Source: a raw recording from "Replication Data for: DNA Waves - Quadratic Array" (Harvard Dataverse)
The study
Cell-free polymer physics. Solutions of purified, stained DNA are driven by pressure through a microfluidic channel holding a square array of fixed micropillars and filmed. DNA length (1 to about 166 kbp), concentration, buffer and pressure vary between recordings. Nothing is alive or enzymatically active.

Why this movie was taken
It is one condition in that collection: 5 kbp DNA, 422 ng/uL, 5x TE with beta-mercaptoethanol (inferred 3%), nominal 100 mbar; sister recordings use 10, 200, 300 and 1000 mbar. It was not chosen for what it shows and may be uneventful. Single-panel widefield fluorescence, 10x, mid-array (inferred). Grey is DNA-bound dye (YOYO-1); brightness roughly follows local DNA amount and illumination. Pillars (pitch about 18 um) and walls are dark. About 1.60 um/pixel (inferred), field about 819 um. 225 consecutive raw frames, 101.7 ms apart, exposure 100 ms, 18.52 to 41.31 s of a 60 s recording. Pressure switching times and flow direction are not recorded. Fluid can pass several pillars between frames; single molecules are not resolved. Contrast is fixed within this movie (gamma 0.8), so brightness cannot be compared between movies.

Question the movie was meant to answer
How is DNA fluorescence distributed among the pillars under this condition, and does the pattern change over time?

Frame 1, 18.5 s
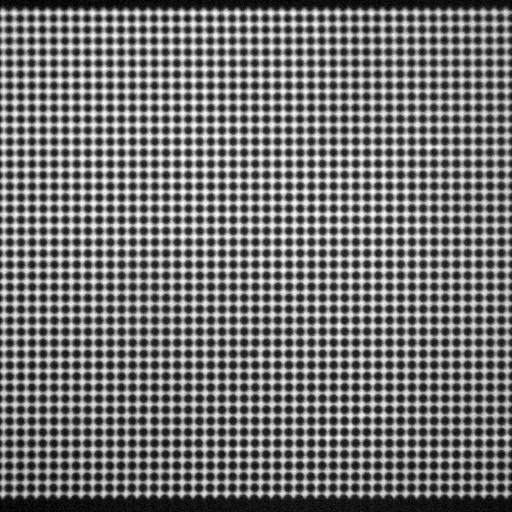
The system is a cell-free solution of 5 kbp DNA held between two channel walls and threaded through a square array of fixed pillars. Each molecule, about 1.7 µm long if stretched, should coil to a few tenths of a micrometre, far smaller than the pores. At 422 ng/µL the coils are probably only near the point where they begin to overlap: nearly ten-fold longer lambda DNA at a similar concentration in the same buffer is about four-fold above overlap (PMC10893274), and shorter coils need more mass to fill space (PMC9611613). They should touch and jostle without entangling. Under pressure, the gaps between pillars squeeze and stretch the polymer, and Brownian motion recoils it. In longer, concentrated DNA, elastic stress that outlasts the passage between pillars is known to cause vortices and travelling concentration waves (PMC10893274). Chains this short probably relax much faster, so the test is whether nominal 100 mbar can still drive such structure.

At this moment the DNA fills the array evenly. YOYO-1 signal peaks in the open pores between four pillars and falls in the narrow gaps, where there is less fluid and optical blur mixes in the dark pillars; this need not mean DNA is depleted there. Neighbouring pores look alike, with no bands, depleted zones or DNA caught on one side of pillars. The gentle dimming across the field is probably uneven illumination. An even solution could be flowing or at rest, and one frame cannot distinguish these.

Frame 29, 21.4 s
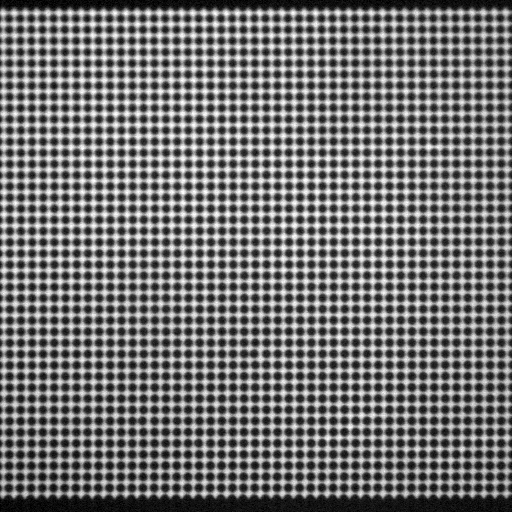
The DNA solution stays uniform over these three seconds: neighbouring pores keep matching YOYO-1 signal, and no bands, depleted pockets or one-sided build-up against pillars appear or travel through the array. Even where the signal varied most, the differences look like frame-to-frame noise.

This steadiness says something about the polymer. Coils of this size probably diffuse only a few micrometres in three seconds, less than one pillar spacing, so diffusion alone could not have erased concentration differences spanning several pores. Such patches were therefore probably neither forming here nor being carried in from upstream. If the solution is flowing, the likely reason is that 5 kbp chains relax within milliseconds to tens of milliseconds, shedding stress before it can build up from pillar to pillar. Fluctuations shorter than the 100 ms exposure would be averaged out, however, and a resting solution would look the same, so flow remains unproven.

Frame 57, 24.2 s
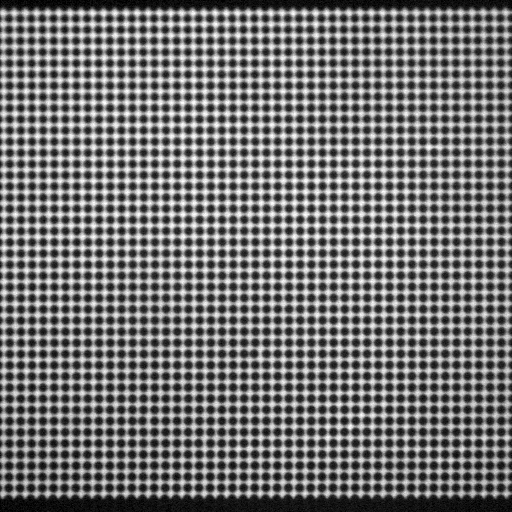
The DNA solution keeps its even, pore-to-pore pattern over these three seconds, with no travelling bands, depleted pockets or asymmetry around pillars. Beneath that evenness the YOYO-1 signal is slipping very slightly. Since the start it has fallen about 0.5% overall, by about 0.7% in a broad set of lanes between one wall and mid-channel and by only about 0.2-0.3% beside the walls. This is far too small to see by eye.

The new information is about slow processes. DNA that was sticking to pillars or being trapped between them should build up and brighten particular pores or pillar edges, and none does, so retention is probably negligible on this timescale. The faint decline could be bleaching, lamp drift, or slightly more dilute DNA arriving, and does not settle whether the solution is flowing. If it is flowing, six seconds without structure make a slowly growing or occasional elastic instability less likely, though a longer wait is needed to exclude rare events.

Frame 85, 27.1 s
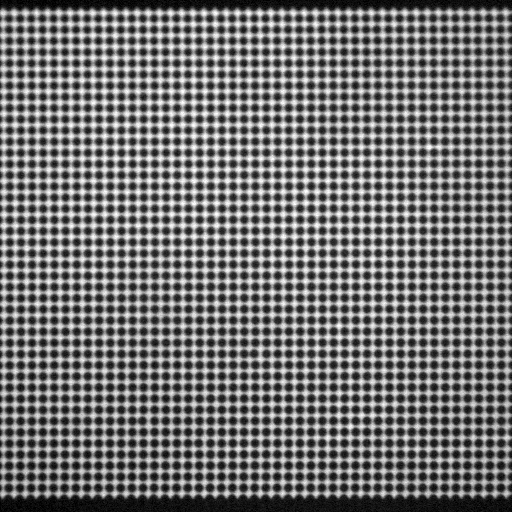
The DNA solution keeps the same pore-to-pore repeat from the interior out to the rows beside both side walls, so no DNA-poor layer is growing along the walls and no wave is entering from them. The slow decline in YOYO-1 signal is in fact smallest beside the walls, about 0.3% since the start, and largest, about 1%, in the lanes between one wall and mid-channel. It runs evenly along the channel rather than from pillar to pillar, so it is a slow drift shared by whole lanes and not a wave.

This evenness limits what can be concluded about the flow. The dye reports how much DNA is present, not whether chains are coiled or stretched, so molecules could be extending briefly in each gap and recoiling in the next pore without altering the signal. Likewise, an evenly mixed solution could swirl without showing it. Nearly nine seconds of uniformity argue against instabilities that redistribute DNA over pore-sized or larger distances, but not against weak elastic flow that leaves concentration even. Fast relaxation of 5 kbp chains remains the probable explanation if fluid is moving, which is still unproven.

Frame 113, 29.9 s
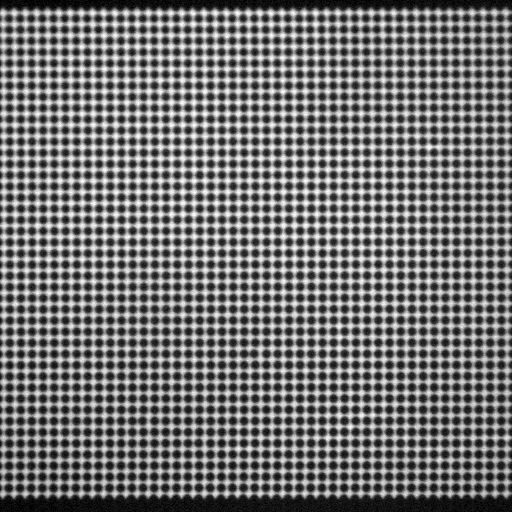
The DNA solution still shows no structure at the scale of pores: YOYO-1 signal repeats from pore to pore, and no bands, depleted zones or one-sided accumulations form or travel over these three seconds. Only the slow, lane-wide decline continues.

One interior pore is about 10% brighter than its neighbours, and a few others, mostly toward one wall, are 6 to 8% brighter. The brightest stays in the same place without growing or spreading. The same pores stand out in sister recordings of this DNA at other pressures, so this is a fixed property of the device or optics, such as a small pillar flaw or a firmly held deposit, and not a patch of free DNA. Nothing suggests ongoing capture. The spot has no visible wake of enriched or depleted DNA, so it does not reveal flow direction or whether fluid is moving. More than eleven seconds of evenness now make large redistribution of DNA from pore to pore less likely.

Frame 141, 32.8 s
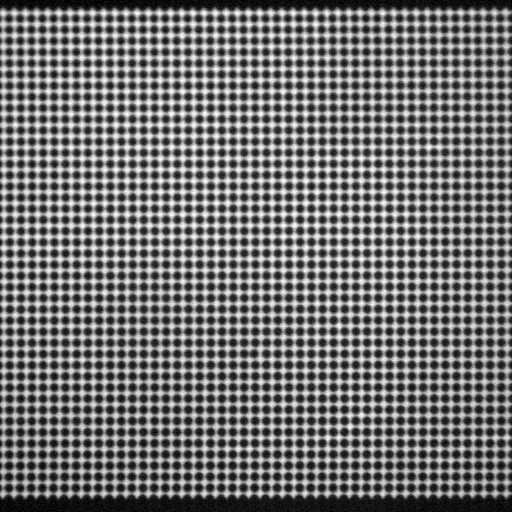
The DNA solution keeps its pore-to-pore pattern, and no bands of pore scale, depleted zones or one-sided build-up form. The slow decline goes on: since the start, the lanes between one wall and mid-channel have lost about 1.7% of their YOYO-1 signal, against about 0.6% beside the walls, evenly along the channel. Lanes that differ from each other but not along their own length would be expected if each is fed by its own stream from upstream, so slightly changing DNA supply is a possible cause, though slow lamp or camera drift could contribute.

Over the fourteen seconds watched so far, 5 kbp coils probably diffuse up to about one pillar spacing. Diffusion could therefore begin to soften differences between adjacent pores, but could not level patches many pores wide. The lasting evenness from pore to pore thus suggests that strong patches are not being made or carried in, whether because short chains relax quickly in flow or because the solution is at rest.

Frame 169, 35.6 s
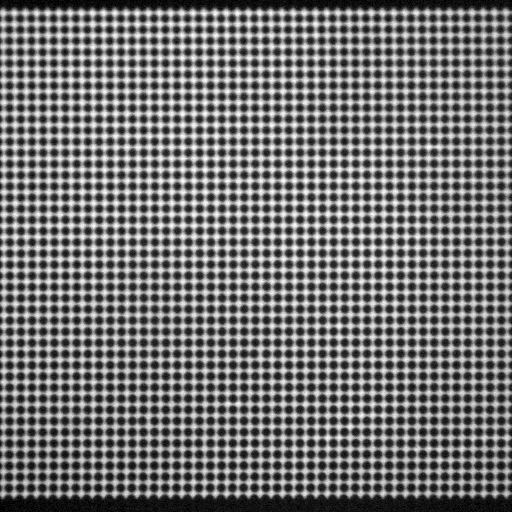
The DNA solution is flowing: a small stained aggregate enters the field at about 33.0 s and is carried along the channel, parallel to the walls, from the dimmer end of the field toward the brighter. It stays in one open lane between two pillar rows, about 150 µm from the nearer wall, and adds roughly a tenth of one pore's signal. It is probably a clump of stained DNA or a dyed particle. It first moves at about 130 µm/s, then speeds up to about 210 µm/s, probably because it shifts into faster fluid farther from the floor, roof or pillars. By 35.6 s it has crossed more than half the field, blurred along its path by the exposure. It neither sticks to a pillar nor changes lane, as expected of steady, straight flow.

At these speeds fluid passes one pillar in roughly 0.08 to 0.14 s. Chains of 5 kbp probably relax in milliseconds to a few tens of milliseconds, scaled down from 1.4 s for concentrated lambda DNA (PMC10893274). They can therefore mostly recoil between pillars, so little elastic stress carries over. Osmotic resistance to crowding should also help keep the DNA even. The surrounding pores show no bands, depleted zones or one-sided build-up, and the brighter pore stays put.

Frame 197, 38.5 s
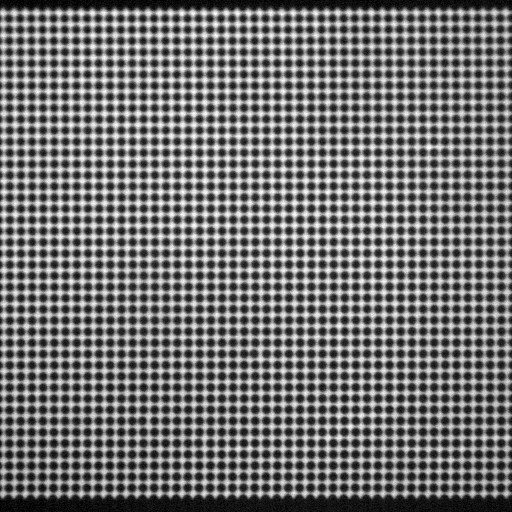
The flow carries the stained aggregate on down the same lane and out of the field at about 37.2 s, now at 210 to 240 µm/s. It has crossed the whole 0.8 mm in about 4.3 s, so the DNA in view is replaced every few seconds. The aggregate stays in its lane to the end and leaves its lane no brighter or dimmer behind it, so there is no sign of vortices trapping material or of sideways swings, and the rest of the array stays matched from pore to pore. A separate bright point at 36.5 s lasts a single frame and covers one or two pixels, so it is probably a camera event and not DNA.

This transit fits weakly elastic flow. Each pillar takes about 0.08 s to pass, longer than 5 kbp chains probably need to relax, even allowing for slower relaxation where coils touch. The aggregate reports only its own path, however, and chains may still stretch briefly in the gaps, where fluid is fastest, without changing the dye signal.

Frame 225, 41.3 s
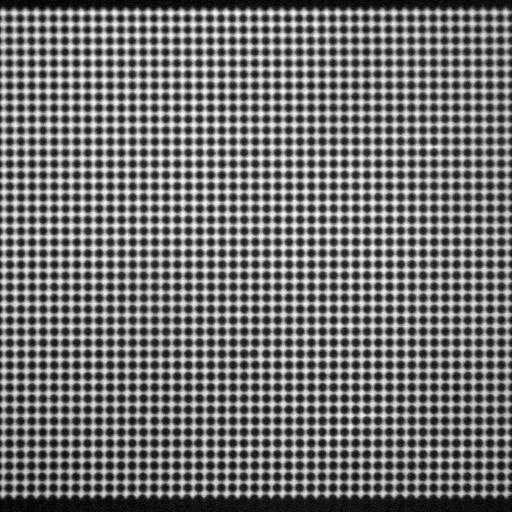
The DNA solution flows on steadily: a second, fainter aggregate enters at about 39.0 s and travels the same way along another lane, about 290 µm from the same wall, at about 190 µm/s, and is still crossing when the recording ends. Two lanes well apart therefore carry fluid in one direction at similar speed, without visible sideways motion, which is what orderly flow predicts. DNA still matches from pore to pore, and the brighter pore stays fixed. Over 23 seconds the only change in the DNA signal is the slow decline, now about 1.8% overall, up to about 2.6% in one set of lanes and about 1% beside the walls.

The exclusion of travelling bands needs one limit: structure carried at this speed is smeared over about one pillar spacing during the exposure, so narrower waves could be missed. Widefield imaging also sums signal through the channel depth, which could hide opposing enrichment and depletion at different heights.

The simplest account is that 5 kbp coils are swept through the array but relax before the next pillar, storing too little lasting stress to overcome the osmotic resistance to crowding.

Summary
This is a cell-free solution of 5 kbp DNA flowing through a pillar array. Each chain should form a coil a few tenths of a micrometre across, small enough to pass the gaps freely, and at 422 ng/µL neighbouring coils are probably just about touching. The gaps stretch the chains and Brownian motion recoils them. Structure would appear if elastic stress built up from pillar to pillar faster than relaxation and osmotic resistance to crowding removed it.

From 18.5 to 41.3 s, the DNA stayed evenly distributed from pore to pore out to the side walls, without travelling bands, depleted zones or one-sided build-up. Flow is shown by two stained aggregates that were carried along the channel in the same direction, each keeping to one open lane between pillar rows: the first from 33.0 to 37.2 s at 130 rising to about 220 µm/s, the second from 39.0 s to the end at about 190 µm/s. Fluid at these speeds takes about 0.1 s per pillar, longer than such short chains probably need to relax. The evenness therefore fits orderly flow of a weakly elastic solution. No tracer crossed before 33.0 s, so earlier flow is inferred.

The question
DNA fluorescence fills the connected space between pillars evenly. It peaks in the open pores and falls in the narrow gaps, probably because of geometry and blur rather than depletion. The gentle large-scale shading is probably illumination. The pattern does not visibly change, but the signal declines slowly, by about 1.8% over 23 s. The decline is about 2.6% in a broad set of lanes between one wall and mid-channel and about 1% beside the walls, and it is even along the channel.

The movie answers the distribution question clearly for structure wider than about one pillar spacing. Narrower waves would be smeared by the exposure, and differences through the channel depth and chain stretching would be hidden. Sister recordings of the same DNA at 10, 200, 300 and 1000 mbar also show no pore-scale bands. Longer lambda DNA at similar concentration does form waves in square arrays at high flow speed, while at low speed its flow looks laminar (PMC10893274).

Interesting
1. The two aggregates act as unplanned tracers. I am confident of their motion and direction. The first sped up by more than half within about 2 s while the second moved nearly steadily. A shift of the first into faster fluid is my guess; a change in overall flow is less likely but not excluded. Tracer beads imaged at several heights would separate these. At 1000 mbar an aggregate streaks the same way, covering about half a millimetre in one exposure.

2. The slow decline differs between lanes but not along them. Sister recordings at 200 to 1000 mbar show similar lane-wide drifts in different places; the shorter one at 10 mbar does not. Slightly changing DNA supply along streamlines is a possible cause, with lamp or camera drift as alternatives; confidence is low. Imaging free dye under the same flow would test this.

3. One interior pore is about 10% brighter than its neighbours throughout, and a few others 6 to 8%. The same pores stand out in the sister recordings, so I am confident this is fixed to the device or optics, but unsure whether it is a pillar flaw or held DNA. Imaging the array before loading and after a DNase rinse would separate these.

